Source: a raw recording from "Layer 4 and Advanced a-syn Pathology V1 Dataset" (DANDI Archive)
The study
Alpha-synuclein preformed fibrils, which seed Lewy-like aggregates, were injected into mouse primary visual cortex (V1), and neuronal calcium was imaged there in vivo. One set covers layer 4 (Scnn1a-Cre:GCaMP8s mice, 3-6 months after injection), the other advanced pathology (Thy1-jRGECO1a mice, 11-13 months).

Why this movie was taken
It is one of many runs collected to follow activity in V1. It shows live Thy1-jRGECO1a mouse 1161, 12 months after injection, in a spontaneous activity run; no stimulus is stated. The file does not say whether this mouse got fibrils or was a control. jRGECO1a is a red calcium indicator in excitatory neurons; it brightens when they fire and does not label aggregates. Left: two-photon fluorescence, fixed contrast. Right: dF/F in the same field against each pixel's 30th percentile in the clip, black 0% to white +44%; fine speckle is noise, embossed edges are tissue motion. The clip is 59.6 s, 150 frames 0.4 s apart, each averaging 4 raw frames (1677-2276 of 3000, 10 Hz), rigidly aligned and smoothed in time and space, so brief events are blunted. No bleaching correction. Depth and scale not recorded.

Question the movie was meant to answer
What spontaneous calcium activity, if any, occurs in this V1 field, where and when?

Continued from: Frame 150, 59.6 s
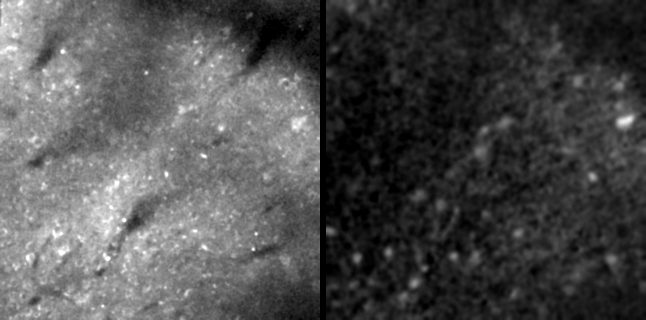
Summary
Excitatory neurons in V1 admit calcium when they spike; jRGECO1a brightens, then fades as the calcium is cleared. Over this minute two kinds of activity overlapped. The whole neuropil rose and fell together about every 3 s, from about 10% below to 14% above its reference, with lows near 0.4, 7.2, 12.4, 28.0, 41.6 and 51.6 s and the highest peaks at 14.4, 24.4 and 32.4 s. On top of this, individual cells, and perhaps dendrites, brightened at different places, usually for one to a few samples. A small ring-shaped cell at the central vessel's upper end fired at 10.0-11.2 s. A ring-shaped edge cell near the upper-left vessel was brightest at 15.2-15.6 and 23.6-24.0 s, a site farther below that vessel at 20.4 s, a lower-left cell at 24.8 s, and a cell below the upper-left vessel at 27.6 s. A site beneath the shadowed corner was bright at 24.0, 40.0, 42.8 and 59.6 s. A cell below the lower-right vessel brightened at 52.0-52.8 s. The apparent blackouts mark the floor of the dF/F display; the fluorescence beneath them changes over about a second.

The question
The movie largely answers this. It shows spontaneous activity of both kinds: a shared neuropil signal covering the field, and sparse, mostly staggered firing of scattered cells. The best evidence for single cells is local brightening in both images while neighbours stay dark or change oppositely: 10.4-10.8 s at the central vessel, 16.8 s in the lower tissue, 20.4 s and 27.6 s below the upper-left vessel, 24.0 s at the left edge, 24.8 s in the lower left, 52.0-52.8 s at the lower-right vessel and 59.6 s beneath the corner. The field-wide swings are probably neural too. The neuropil brightens while the bright puncta between it keep their light, position and sharpness, which neither a focal shift nor a change in laser power would produce, and the local events fall mainly in the high phases. In other mice the neuropil calcium signal is coherent over at least 200 µm [PMC5519560] and follows the local field potential [PMC9950142]. Real disturbance of the tissue is limited to short spells, clearest at 56.0-57.6 s. The averaging hides single spikes and fine timing, no electrical recording confirms the shared signal, and nothing here can be attributed to alpha-synuclein.

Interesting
1. Several neurons seem to fire repeatedly, each on its own timetable. The site beneath the corner is bright at 24.0, 40.0, 42.8 and 59.6 s, a ring-shaped cell near it at 14.4, 16.8 and 36.0 s, one near the upper-left vessel at 18.0, 46.8 and 50.8 s, and one by the lower-left vessel at 16.0 and 46.0 s. They may be unusually excitable or share input. I am fairly confident of recurrence, not of coupling. Correlating segmented traces over the full recording, with the neuropil signal regressed out, would test this.

2. Sites beyond the central vessel's upper end line up at 59.6 s, and an elongated signal there was raised at 48.0 and 58.0-58.4 s. This could be one dendrite with calcium along its length, or neighbouring cells sharing input. My confidence is low; faster volumetric imaging with sparse labelling could separate these.

3. Several bright puncta, such as one between the upper-left vessel and the corner, keep their brightness while the neuropil around them rises and falls. jRGECO1a is known to collect in LAMP1-positive lysosomes in mouse V1, where it does not respond [PMC4846379]; in an animal this old lipofuscin is also possible. My confidence that they are blind to spiking is fairly high, and in their identity moderate; emission spectra, unlabelled aged controls and LAMP1 staining would test it.

